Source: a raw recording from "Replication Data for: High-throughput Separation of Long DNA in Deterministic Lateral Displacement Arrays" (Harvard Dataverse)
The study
The authors drive purified, stained DNA by pressure through PDMS micropillar arrays (deterministic lateral displacement, which sorts by size) and test how DNA length, concentration and flow speed affect its path. No cells or enzymes; motion is passive transport.

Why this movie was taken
It is one of a series mixing long phage lambda DNA (48.5 kbp) at three concentrations with a fixed background of short ladder DNA (0.25-10 kbp, 100 µg/mL), at several pressures. Here lambda is 117 µg/mL, in 1x TE plus Pluronic at 22 °C, at 10 mbar (about 76 µm/s in the gaps). The view is the array outlet; sample was fed in along one side, beside DNA-free buffer. Flow is right to left (inferred). Both panels show the same region at the same time: left, lambda (YOYO-1); right, ladder (YOYO-3). Sides and dyes are inferred, panels are not registered, and bleed-through is uncorrected. Pillars are unstained; pitch about 18 µm, gaps 2.8 µm. Widefield, 10x, 1.6 µm/pixel, 220 consecutive frames 51.7 ms apart (exposure 50 ms), 24.27-35.60 s of a 60 s recording; time of flow start unknown. Light smoothing, fixed contrast per panel, gamma 0.7; brightness is not comparable between panels.

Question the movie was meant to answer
Where across the array's width do the long and short DNA leave it at this concentration and pressure, and do their positions differ?

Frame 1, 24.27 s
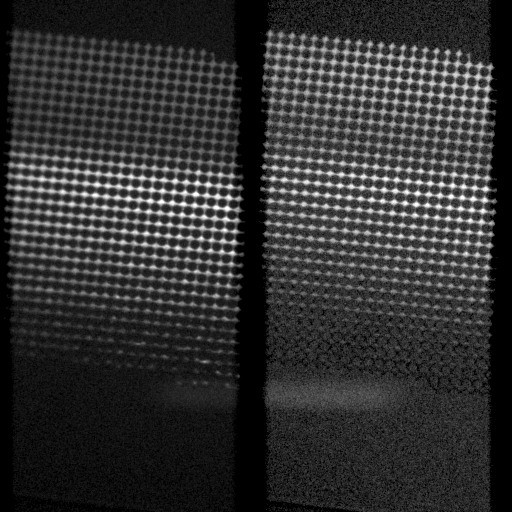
Two DNA populations are being carried passively through a pillar array. Each lambda molecule is a flexible coil, in dilute solution roughly 1.5 µm across, while the ladder fragments are much smaller. In deterministic lateral displacement, particles above a critical size are steared along the tilted pillar rows, whereas smaller ones follow the average flow. For rigid spheres the usual formula (PMC8951003), with these 2.8 µm gaps and a one-row shift every 50 pillars, puts that size near 0.6 µm: well below a lambda coil, and about that of the longest ladder fragments (my estimate). DNA complicates this because it deforms in shear. One estimate puts lambda's overlap threshold near 100 µg/mL (implied in PMC10893274), so at 117 µg/mL the coils may just begin to crowd one another. The experiment asks whether size still sets the exit position.

The array is already carrying DNA in continuous, orderly bands with no obvious waves. Lambda concentrates in a broad mid-width band, with a sharp boundary against a weaker region on one side and a gradual fade on the other, ending in a sparse fringe. The brightest fringe streaks are probably clusters rather than single coils: each carries about a seventh of the signal of a whole pore in the dense band, which should hold hundreds of lambda copies or more unless strongly diluted. Ladder is strong at the array edge where lambda is weak, so the distributions differ but overlap. Its second maximum coincides with lambda's band and could be co-transported or displaced ladder, dye exchange or bleed-through.

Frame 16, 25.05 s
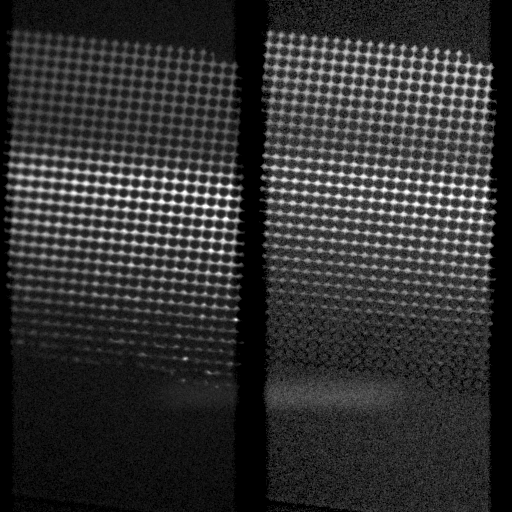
Lambda is travelling through in near-steady flow, and its faint outer fringe now reveals the carriage directly. One bright object there moves smoothly downstream along its pillar row, covering about 1.7 pitches, or roughly 39 µm/s. That supports the inferred flow direction and fits 76 µm/s in the gaps, because fluid slows in the wider pores between them. Following the tilted row suits displacement, but with a row shift of only one in 50 pillars a zigzagging object would look the same over so short a distance.

The object starts as a streak longer than a 50 ms blur should produce and later looks compact. This is probably deformable DNA drawn out by a gap and then gathered up in a pore. It is too bright to be one lambda coil and is probably a cluster. Another bright object has entered upstream.

Both DNA profiles, including lambda's sharp boundary, hold their position. At this speed DNA crosses only a small part of the view, so this shows short-term stability, not full replacement of the DNA.

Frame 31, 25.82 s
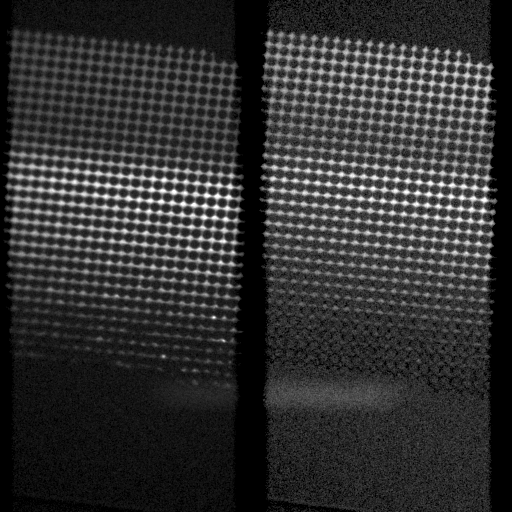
Bright lambda clusters in the sparse fringe are being drawn out and gathered up once per pillar pitch. The object followed before advances two more pitches, elongated and dimmer as it passes through gaps and compact and brighter between them, and two objects entering upstream show similar changes. Each advances fastest when elongated, so motion blur contributes, but 50 ms at the average gap speed should smear it by only about 4 µm, and the longer streaks reach 10 µm or more. Becoming compact need not mean elastic recoil: the front of an object slows on entering a pore and its tail catches up. A published lambda relaxation time of 1.43 s (PMC10603618) exceeds the time between pillars, although it may not apply to this buffer.

The two objects tracked throughout average about 46 µm/s, slightly above the earlier estimate, probably because that shorter track sampled the slow and fast phases unequally. Both stay in their own rows with no sideways hop, as displacement predicts, but this is still far too few pillars to test a zigzag. Lambda's sharp boundary and ladder's broader profile remain unchanged, so the exit positions are stable so far.

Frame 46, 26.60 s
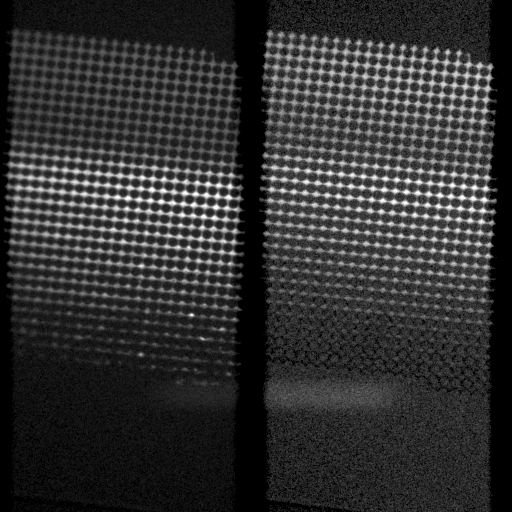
Lambda clusters in the sparse fringe go through another two rounds of drawing out and compaction, one per pillar. The object followed from the start and one of the two that entered upstream each go from compact to compact while advancing almost exactly two pitches, about 47 µm/s, so their cycle repeats with pillar spacing. The third, in a neighbouring row, is out of step and elongated while they are compact. That ties the shape change to each object's position between pillars and argues against a pressure pulse or focus drift, which should affect all three together.

All three keep to their tilted rows. The longest track now spans nearly six pitches without a hop, too short to test a zigzag that would hop about once in 50 pillars. Another elongated object has entered between their rows. At the array's outermost edge, where one row of pores ends, faint DNA runs along the border at about 100 µm/s without pausing, probably because that lane is more open.

Neither DNA profile visibly changes, so lambda's sharp boundary and ladder's exit positions remain steady.

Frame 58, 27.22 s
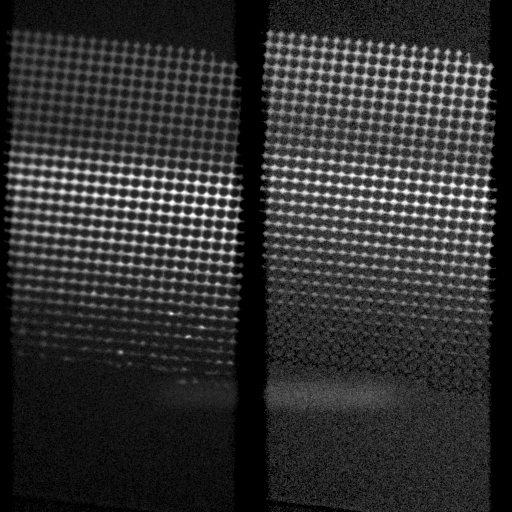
Lambda clusters in the sparse fringe keep alternating between slow and fast phases as each passes from pore to gap. The leading object in the row nearest the dense band moves at roughly 30 µm/s while compact and around 70-80 µm/s during its two elongated phases, close to the stated gap speed. That speed change alone would stretch a deformable object about 2.5-fold per gap and compress it again in the next pore. With blur, this could explain streaks of 8-10 µm; longer ones would need shear near the pillars or a loosely joined cluster.

An object two rows farther out is compact when this one is streaked, again arguing for local flow rather than a pressure pulse. The newcomer between them now joins the cycle, sharpening twice. All four stay in their rows. The longest track spans between seven and eight pitches without a hop, still a small part of the roughly 50 pillars per zigzag hop. Neither population's exit profile visibly shifts.

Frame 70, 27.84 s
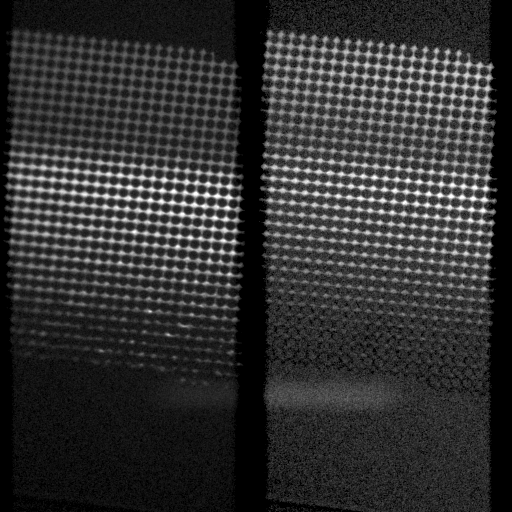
The lambda clusters in the fringe do not all run at one pace, so objects in neighbouring rows drift in and out of step. The one nearest the dense band and its neighbour one row out elongate together at first. The former then takes about 0.3 s per pillar, the latter nearer 0.4 s, so one is compact when the other is next stretched. Flow in a gap is fastest mid-stream, so an object passing closer to a pillar probably lags; a larger one, or different local resistance, could also explain it. Across the four tracked objects, speeds are roughly 49-57 µm/s, partly because their phases are sampled unequally.

All four keep to their rows, and the longest track exceeds nine pitches. The rows tilt about 1 in 10 in the camera view, but the channel wall is tilted almost as much. Relative to the flow the shift is only about 1 in 50, so a zigzagging object would hop about once in 50 pillars and this track cannot yet separate the two modes. Both populations' exit profiles remain unchanged.

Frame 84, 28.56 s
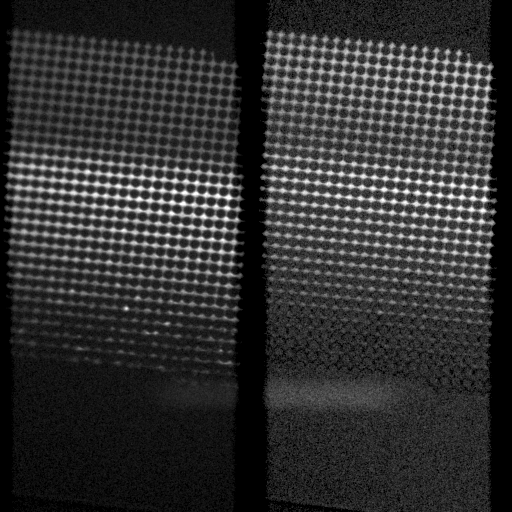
The lambda clusters in the fringe keep different paces over successive pillars, so the difference is probably a lasting property of each one's path or size rather than chance timing. The object nearest the dense band advances about 2.1 pitches (51 µm/s) and the farthest-out one about 1.9 (47 µm/s), while the first one's neighbour covers only about 1.5 (38 µm/s), though unequal phase sampling adds to the gap. The slower ones may pass closer to pillars, or be larger.

The object one row farther out, compact until now, is drawn across two pores and shows a second, trailing spot. A single coil should not divide this way; a cluster of several molecules could.

The outermost tracked object also carries ladder-dye signal, about a quarter of its lambda signal in display units, whereas the neighbour of the innermost shows only about 6%. Bleed-through should give a fixed ratio, so it cannot explain all the ladder-dye signal travelling with lambda; some short DNA or dye moves with these clusters.

All four keep to their rows, and the longest track spans just over eleven pitches. Neither population's exit profile visibly shifts.

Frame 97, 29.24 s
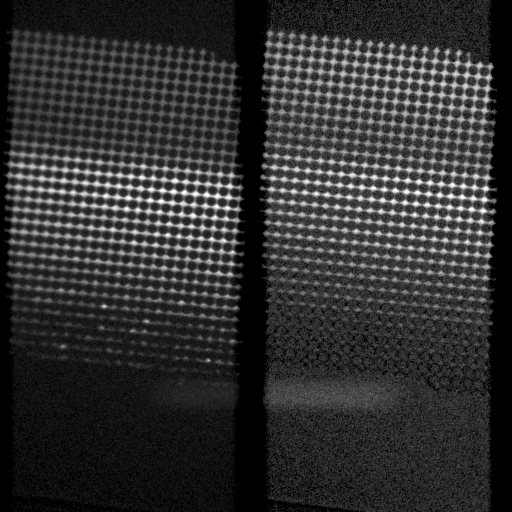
The lambda clusters in the fringe keep their separate paces. The object nearest the dense band advances two pitches, compact at start and finish, at about 0.34 s per pillar (53 µm/s). Its neighbour one row out covers about 1.7 pitches and the outermost tracked one about 1.6, each near 0.4 s per pillar. Unequal sampling of slow and fast phases adds to the spread, but the innermost object has been ahead in each recent interval, so its path or size probably differs.

The object in the next row out, drawn out in the previous interval, resolves into two spots of similar brightness about one pitch apart, merging briefly into a streak as they pass gaps. It was a single compact spot earlier, so a cluster has probably divided between successive pores; at 18 µm, the spacing approaches lambda's full stained contour length, which makes one stretched coil unlikely.

All keep to their rows; the longest track spans nearly thirteen pitches, still too short to exclude a rare hop. Neither population's exit profile shifts.

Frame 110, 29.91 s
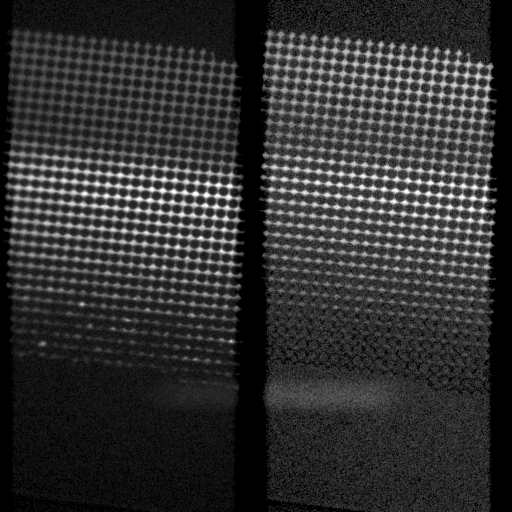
Lambda clusters in the sparse fringe keep stepping through the pillars at close to their earlier paces. The one nearest the dense band completes two slow-fast cycles and advances two pitches (about 53 µm/s), sharp in the pores and smeared between them. The outermost tracked object takes about 0.37-0.39 s per pillar. The innermost one's neighbour covers slightly less ground than it, as before.

The two spots in the next row out do not recoil into one. The leading spot moves ahead of the trailing one and their spacing grows from about one pitch to between 1.2 and 1.7, which supports two separate bodies over one stretched coil.

All keep to their rows. The longest track exceeds fourteen pitches, and the tracks together cover nearly 50 without a hop, where a zigzag at this row shift would give about one. More tellingly, lambda's sharp boundary stays with the pillar rows: across the view it shifts by about 0.1 row, where a boundary following the mean flow should shift by about 0.4. That favours displacement for the dense band as well.

Neither population's exit profile visibly shifts.

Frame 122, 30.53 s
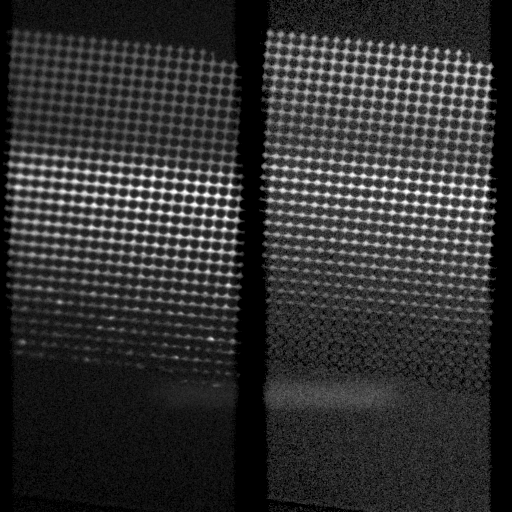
Lambda clusters in the fringe keep up the slow-fast rhythm set by the pores and gaps, and the supply from upstream continues. The one nearest the dense band crosses two pillars, compact at start and finish, at about 0.30 s each (60 µm/s). It took about 0.38 s when it entered and 0.33-0.34 s in mid-view, so it is quickening, perhaps because it has drifted toward mid-gap. Its neighbour covers only about 1.5 pitches and ends elongated. The outermost tracked object, now about one pitch from leaving the view, covers about 1.8.

A bright object recently arrived upstream shows the same cycle, alternating between streak and compact spot while advancing about 1.7 pitches. This independent object supports drawing out and blur tied to pillar position.

None hops sideways, and the longest track exceeds sixteen pitches, about a third of the distance over which one zigzag hop would be expected. Both populations' exit profiles hold.

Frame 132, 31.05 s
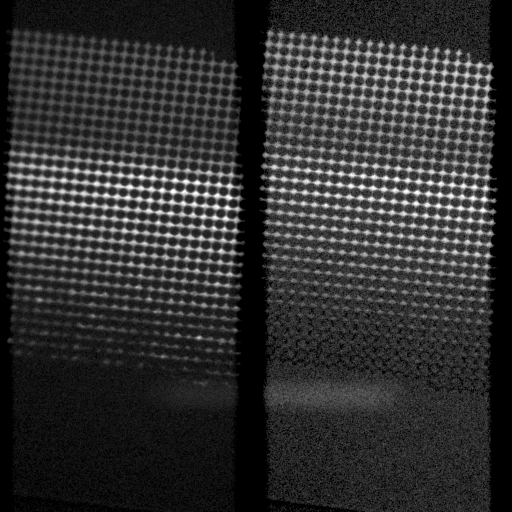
Lambda clusters in the fringe are still paced by the pillars, most clearly the bright one recently arrived upstream. It creeps at roughly 20 µm/s while compact in a pore, stretches into a streak and covers most of a pitch in about 0.2 s, then is compact and slow again. It advances only about 1.2 pitches because the interval holds two slow phases and one fast one, so its low average need not mean a slower object.

The object nearest the dense band takes about 0.28 s per pillar, after 0.38 s on entry and 0.30 s in the last interval. The quickening spans many pillars, so it is real rather than a timing error, perhaps from drifting toward mid-gap; faster local flow is an alternative.

The outermost tracked object reaches the downstream limit of the view, ending the longest track at about 17 pitches without a hop. That fits displacement, but a zigzag hopping once in about 50 pillars would usually show none over this distance either. Neither population's exit profile visibly shifts.

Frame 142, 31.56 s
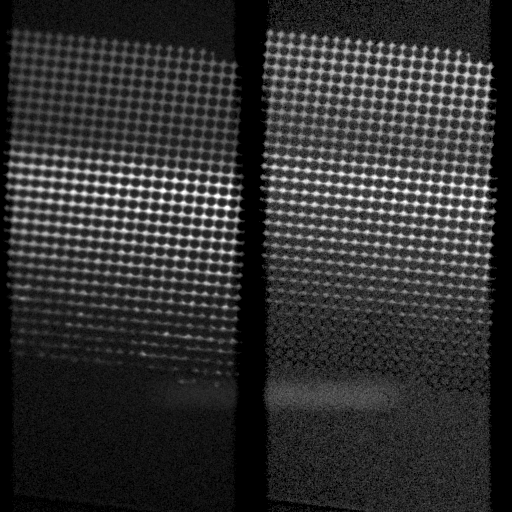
Lambda clusters in the fringe still slow in pores and rush through gaps, each on its own timing. One in an outer row shows this clearly: it is stretched at first, becomes bright and compact, stretches again, then is compact about one pitch downstream some 0.25-0.3 s later. Farther along, the one closest to the dense band near the outlet covers about 1.5 pitches (roughly 53 µm/s) and ends elongated; timed from pore to pore it still needs only about 0.3 s per pillar, so its quickening is holding. Its neighbour one row out covers only about 1.2, having spent much of the interval compact and slow.

The bright upstream arrival now shares its row with compact spots in several pores. It can still be followed, covering about 1.2 pitches (40 µm/s). A fainter group about two pitches ahead of it moves more slowly, near 30 µm/s, so it is catching up. The objects that can be followed keep to their rows. Neither population's exit profile visibly shifts.

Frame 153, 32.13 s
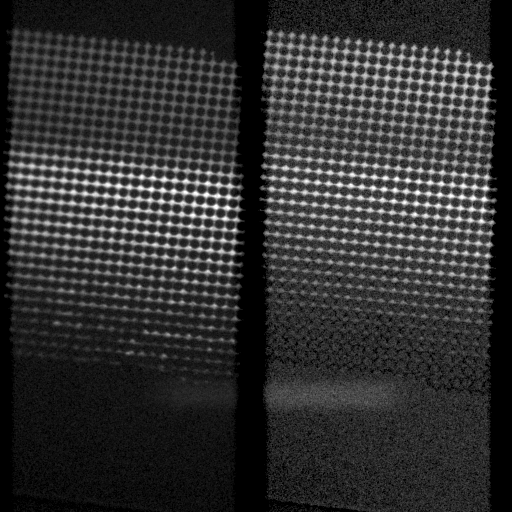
Lambda clusters in the fringe are still paced by pores and gaps, and their progress is again uneven. One in an outer row stays compact in its pore for about 0.2 s, then moves on to the next and ends elongated, covering roughly 1.4 pitches (near 45 µm/s). Farther downstream, one closer to the dense band starts compact, ends as a streak and also covers about 1.5, while its neighbour one row out advances only about 1.2. Part of this spread is unequal sampling of slow and fast phases, but an object held longer near a pillar could also contribute. In the crowded row, the bright arrival keeps closing on the slower group ahead of it, so objects in one row do differ in pace.

A bright object at the fringe's inner side leaves the view after about 20 pitches without a visible hop. The others that can be followed also keep to their rows. Together the completed and current tracks cover some 80 pitches with no hop, where a zigzag should give one or two, which modestly favours displacement.

Lambda's sharp boundary and ladder's broader profile do not visibly shift, so supply and exit positions remain steady.

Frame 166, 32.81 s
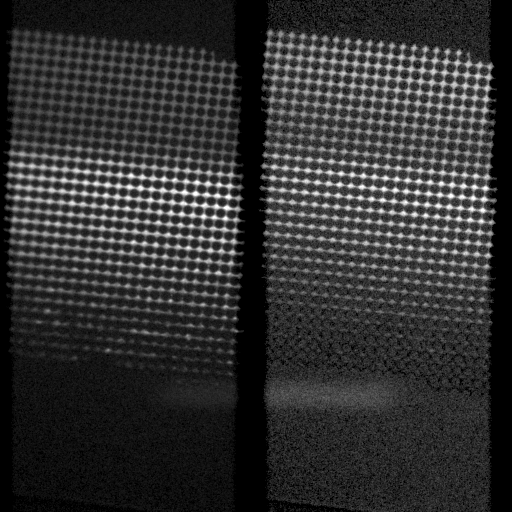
Lambda clusters in the fringe step through the pillars on a shared cycle but not in a shared phase. One in an outer row and one several rows closer to the dense band, farther downstream, both begin stretched, become compact in a pore, stretch again and recompact about one pitch on, roughly 0.36 s later. Each covers about 1.6-1.8 pitches overall. A third, in the row just outside the latter, is compact in its pore while these two are smeared between pores, and covers about 1.6. Local flow around each pillar therefore still explains the cycle better than pressure pulses. The pace itself is not common to all: in the most crowded fringe row, the bright object runs at about 50 µm/s and closes on a group ahead that moves at about 30-35 µm/s. A different height or distance from the pillars, or a different size, could set such lasting differences.

All three keep to their rows. As the bright object meets the slower group, the crowded row shows streaks in several successive pores and the individual spots begin to merge. Neither population's exit profile visibly shifts.

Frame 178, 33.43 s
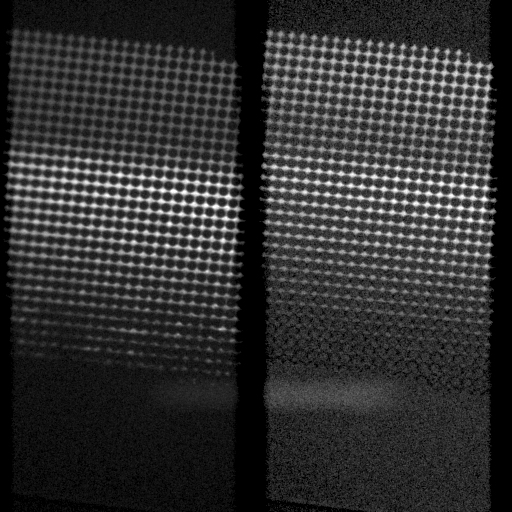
Enough time has now passed to test the stability of the DNA streams more strongly. At fringe speeds of about 48 µm/s, lambda DNA crosses the roughly 20-pitch view in about 7.5 s, and the moving grain in the dense band gives similar speeds, mostly 35-55 µm/s. After 9.2 s, the DNA first seen should therefore nearly all have left. Lambda's sharp boundary and ladder's broader profile nevertheless hold their places, so they probably reflect steady supply and routing rather than one batch passing through. My early caveat that the DNA had not been replaced no longer applies to lambda.

A bright object has just entered upstream, one row inside the crowded fringe row. It first appears streaked, brightens as it becomes compact, and ends elongated again while keeping to its row; a slower, fainter group lies ahead of it. One in an outer row starts compact, advances about 1.8 pitches (roughly 52 µm/s) and ends as a streak, also without a hop. In the crowded row, the bright object has largely merged with the slower group it was catching.

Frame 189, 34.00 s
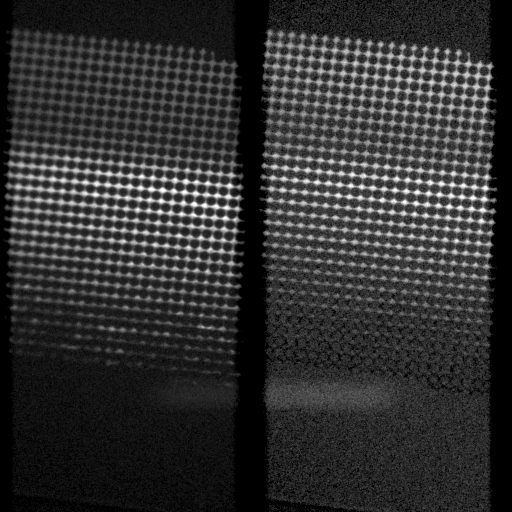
Lambda DNA in the crowded fringe row travels for a while as a train. A run of signal about three to four pitches long (roughly 55-70 µm) moves downstream by more than one pitch, at times merging into a nearly continuous line and ending as spots in successive pores. That is several times lambda's stained contour length (around 20 µm), so it cannot be one ordinary molecule. It has formed where a bright object, moving at about 50 µm/s, catches a slower group in the same row. Separate bodies sharing a streamline therefore explain it better than molecules joined end to end through lambda's cohesive ends, which should move together.

The bright object that recently entered one row inside the crowded row becomes compact once and ends stretched. It covers about 1.5 pitches (near 50 µm/s). One in an outer row covers a similar distance and ends as a streak. Neither hops sideways.

Lambda's sharp boundary and ladder's broader profile remain in place.

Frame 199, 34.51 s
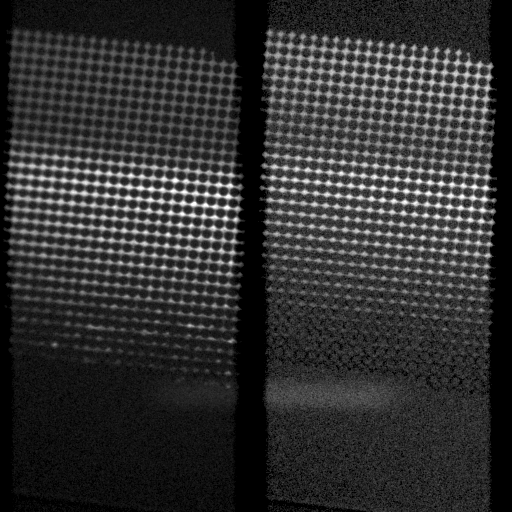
Lambda clusters in the fringe are still paced by pores and gaps. One in an outer row begins stretched, then becomes compact and creeps through its pore for about 0.15 s. It smears across the next gap and is compact again about one pitch downstream, some 0.35-0.4 s after it first compacted. Upstream, the bright object one row inside the crowded row also ends compact. They cover about 1.6 and 1.3 pitches without a hop.

The train in the crowded row moves on by a little more than one pitch and is now a shorter streak of about two to three pitches, with its brightest part at the front and fainter signal lagging behind. The faster object has probably passed through the slower group and is drawing ahead, which suits separate bodies rather than a linked chain. Another bright object has entered that row upstream.

Neither population's exit profile visibly shifts.

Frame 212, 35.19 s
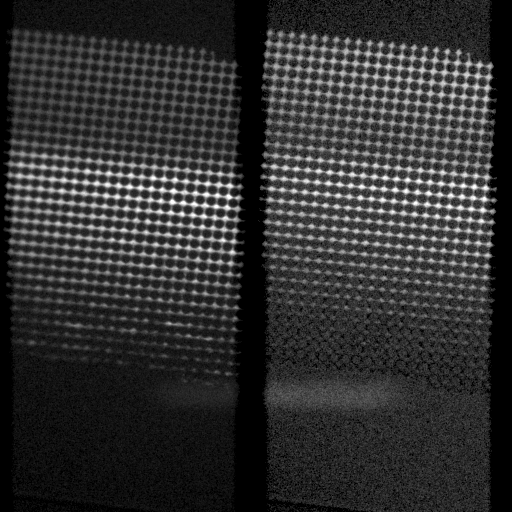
Lambda clusters in the fringe complete about two more pore-to-gap cycles. The outer-row object begins compact, lingers in its pore for about 0.1 s, then smears and recompacts twice, advancing two pitches (about 55 µm/s). The bright object one row inside the crowded row is also compact at start and finish and covers about 1.7-1.8 (near 47 µm/s), still in its row. The newcomer in the crowded row covers about two. Compact-to-compact timing therefore still leaves a real spread in pace, as expected if each passes the pillars at a different distance or differs in size.

The train in the crowded row shortens further, to about two pitches, and fades. Its leading part twice condenses into a bright spot, about 0.36 s and one pitch apart, with fainter signal trailing farther behind. That suits a fast object leaving slower ones behind better than one rigid aggregate or a linked chain.

Neither exit profile visibly shifts: lambda stays mid-width with a sharp boundary, while ladder reaches the array edge.

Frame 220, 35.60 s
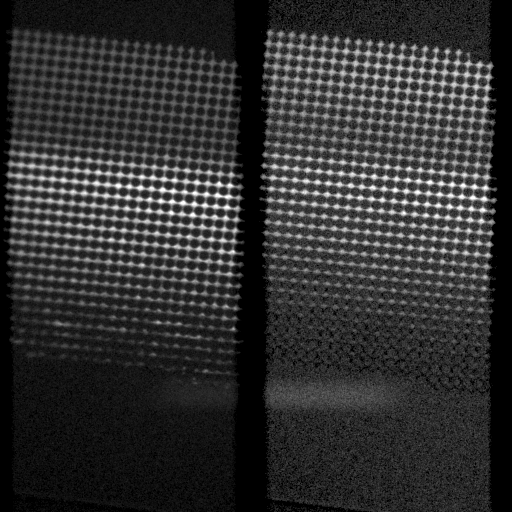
Lambda in the fringe goes through one more pore-to-gap cycle before the record ends. A bright feature near the outlet, the front of the train, starts as a streak, then becomes compact and creeps at roughly 20 µm/s for about 0.1 s. It stretches again as it speeds up toward the gap velocity, covering about 1.2 pitches overall. A bright object upstream in the same row stays compact at nearly the same moments, then also smears. Neither hops, though this is too short to exclude a rare zigzag.

Neither exit profile visibly shifts. Over 11.3 s, about 1.5 view crossings at fringe speed, lambda has left mainly in a mid-width band with a sharp boundary and a fading fringe, while ladder has extended to the array edge. The positions therefore differ but overlap, consistent with lambda being displaced more than ladder. Ladder's shared maximum is mostly not bleed-through, because the ladder-to-lambda ratio varies about fourfold between bright objects and the lowest ratio could supply only a small part of it. Whether it is co-transport, dye exchange or displaced long ladder, and whether lambda's band moves collectively, remain unresolved here.

